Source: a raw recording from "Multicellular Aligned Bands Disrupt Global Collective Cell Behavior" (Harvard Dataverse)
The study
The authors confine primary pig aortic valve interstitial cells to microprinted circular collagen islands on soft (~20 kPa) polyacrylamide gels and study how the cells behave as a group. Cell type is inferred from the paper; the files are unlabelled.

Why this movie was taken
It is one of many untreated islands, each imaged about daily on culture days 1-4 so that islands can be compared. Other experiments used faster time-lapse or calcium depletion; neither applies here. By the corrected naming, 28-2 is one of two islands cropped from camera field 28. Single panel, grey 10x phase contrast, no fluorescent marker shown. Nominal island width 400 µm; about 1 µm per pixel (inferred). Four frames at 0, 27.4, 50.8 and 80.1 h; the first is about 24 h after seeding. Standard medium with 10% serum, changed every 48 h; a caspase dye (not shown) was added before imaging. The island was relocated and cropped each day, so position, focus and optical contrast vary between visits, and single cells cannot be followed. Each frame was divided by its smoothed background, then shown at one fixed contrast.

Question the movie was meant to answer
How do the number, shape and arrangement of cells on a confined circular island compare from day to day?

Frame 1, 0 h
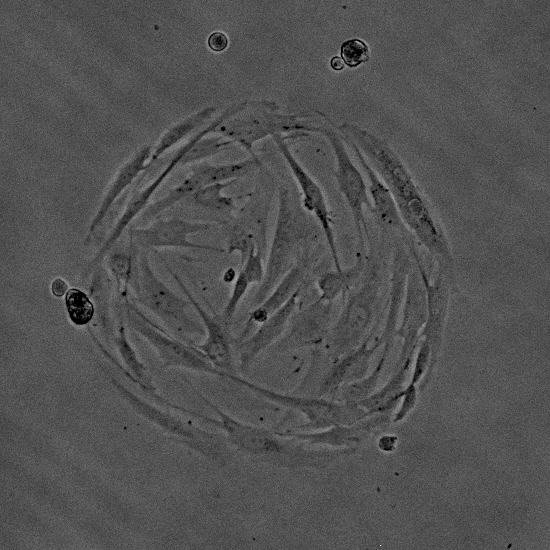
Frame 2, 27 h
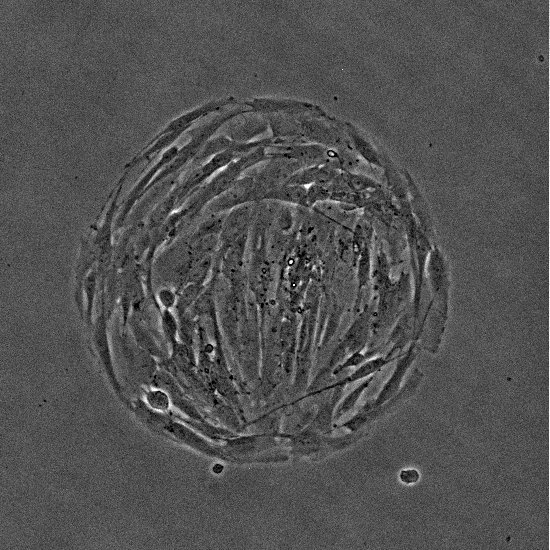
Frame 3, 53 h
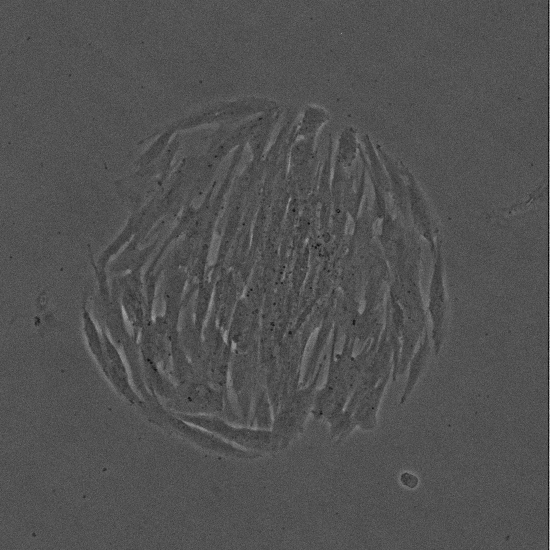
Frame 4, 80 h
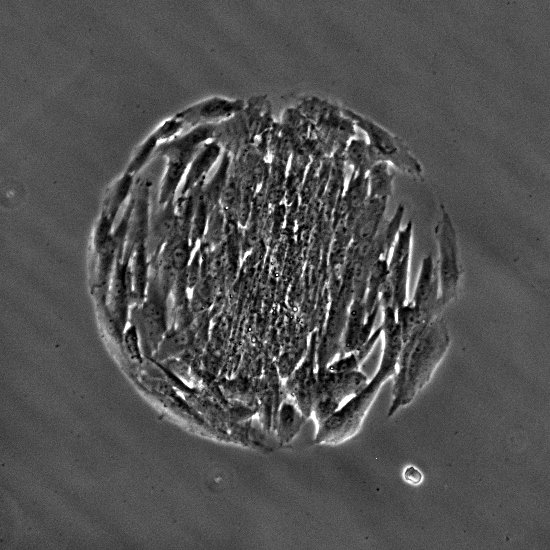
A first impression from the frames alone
The sheet parts inside the rim, between edge-following and axial cells, leaving anchored rim cells outside the opening. At 80 h a clear space separates a few curved spindles, still on the boundary, from straight cells of the core that lean away from the rim there. A compact, partly isolated cell group sits on the rim beside the deep notch. At 53 h this flank was more continuous. The core therefore seems to have separated from its rim cells instead of the whole edge peeling inward. A plausible guess is that the interface between two cell orientations is the weak seam: axial cells pull mostly along their length and hold poorly sideways onto rim cells. Cell death at that place, or a thin lamella that phase contrast does not show, could look the same.

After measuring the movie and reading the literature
Day-4 rim gap; cell-direction clash not supported
On one round island of heart-valve cells a bare gap opened at the side by day 4, with a cell left on the rim along only half of it, and measurements of cell direction did not support a clash of directions as the cause.

The tests that would establish a cause cannot be run here: there is no membrane, death, adhesion or force signal, and no frames between visits. The one available test of the proposed cause, cell direction, came out against it without excluding it.

What is seen is one opening on one of three measurable islands. By 80 h a bare space lies on the right flank. Its texture is close to that of empty gel, and it connects to the outside at all four thresholds. One spindle stays on the boundary outside its lower half. Above that spindle the rim is missing for about 12 of 28 degrees, so the edge itself broke. Rim texture there fell from 3.3 to 1.6 times the outside level between visits. Cells bridge the flank between opening and notch, and a crescent and a small mouth beside rim cells were already present at 53 h.

The proposed cause was a weak interface between cells of different direction. A near-vertical band meets the edge steeply at top and bottom and runs nearly along it at the sides, where this opening lies. Three of four inner cell bodies are within 17 degrees of the rim spindle; the fourth is about 30 away. At 53 h the mismatch in the opening sector was 3-18 degrees over 18 settings, and 51-100% of rotated sectors were as steep or steeper.

Several results go the other way. The part that became bare exceeded the ring median in 7 of 18 settings. Its upper neighbourhood read 36-39 degrees, and upper inner cells lie 27-42 degrees off the edge direction. On the two comparison islands the main bites sit at 56 and 87 degrees.

Across three islands, 81 of 107 bright clefts separate cells differing by 30 degrees or less and 26 exceed that. These values match random sites at the same radius, so clefts prefer neither mismatched nor parallel neighbours. One island's outer clefts lean towards mismatch, within chance.

The simplest account, an inference at about 50%, is sideways separation of elongated cells with retraction or loss of a rim cell. Cell death is a serious untested rival, and a thin lamella is not excluded. Contrast differences between visits cannot explain the void, though they limit comparison of narrow clefts.

The source paper could not be opened; its dataset record does not mention such gaps. The nearest paper opened models holes in ordered cell sheets. What remains is a single, probably ordinary case. Hourly imaging with membrane and death markers would show how the gap opened.

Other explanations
A) Weak seam at an orientation mismatch (first reader), about 15%. Its test came out against it, without excluding it. Cross-cleft medians are 14, 18 and 14° against random 14, 23 and 14° (share of random medians at least as large: 0.56, 0.89, 0.50). For outer clefts they are 15, 22 and 24° against 19, 25 and 20° (0.76, 0.66, 0.25); island 19-1's outer clefts lean the predicted way, within chance. The measure recovers a synthetic 60° seam. At 53 h the opening sector's median rim-to-inner mismatch was 3-18° over 18 settings, below the ring median in 16, tied in 1, above in 1; 51-100% of rotated sectors were as steep or steeper. For A: the part that became bare read 3-28° and exceeded the ring median in 7 of 18 settings, and the upper end read 36-39°.
B) Loss or death of a rim cell, about 25%. For: rim cover was lost at -30° to -20°. No clear debris is seen; the caspase channel is absent, so death cannot be tested.
C) Thin lamella invisible in phase contrast, about 8%. For: one patch is slightly darker than outside (75.6 v 77.9), a faint line follows the rim, and texture sits just above the outside 95th percentile (1.6 v 1.5). Against: bright halos on the inner walls and connection to the outside. Needs a membrane label.
D) Imaging or processing, about 2%. Background division and contrast changes could alter grey level and narrow clefts, but not remove a rim cell's texture from one sector while other sectors gain contrast.

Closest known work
Nearest opened: PMC13469578 (passages read). It models spontaneous persistent holes and cites MDCK sheets on soft polyacrylamide where holes correlate with nematic defects. Same: gaps in an orientationally ordered layer on soft gel. Different: modelled or epithelial sheets. What remains here is one rim gap in a spindle-cell island, with no demonstrated mechanism.
PMC8478414 (passages read): rat embryonic fibroblasts on 344 µm circles condense and carry tensile prestretch; active dewetting is discussed. Same: fibroblast-like cells on a circle. Different: rigid substrate, radial alignment at the boundary, no gap in the passages read.
PMC10019763 (opened; no match for hole, tear, rupture or gap): abstract describes myoblast sheets as contractile nematics.
PMC8767198 (not opened; abstract start only): predicts alignment and defect positions of spindle cells in confined shapes.

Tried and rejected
The earlier statement that the 53 h sector mismatch was 6° held for one setting; 18 settings give 3-18°. The claim that clefts between parallel neighbours are the usual pattern is narrowed: most are near-parallel, but no more than random sites. Texture segmentation makes false openings in faint cells at 53 h and in movie 2-1 (2470 px at upper left at 53 h is mostly faint cells), so those areas are not used, except the visible lower-right mouth. The main bays' core-tangent mismatches on three islands (34, 56, 87°) are too few to test, and two of the three exceed the 45° expected for random positions, which leans towards the first reader's idea. The cleft test covers bright interior clefts, not the dark-grey opening. Tests that could not be run: membrane label, caspase, cadherin, traction and hourly imaging.

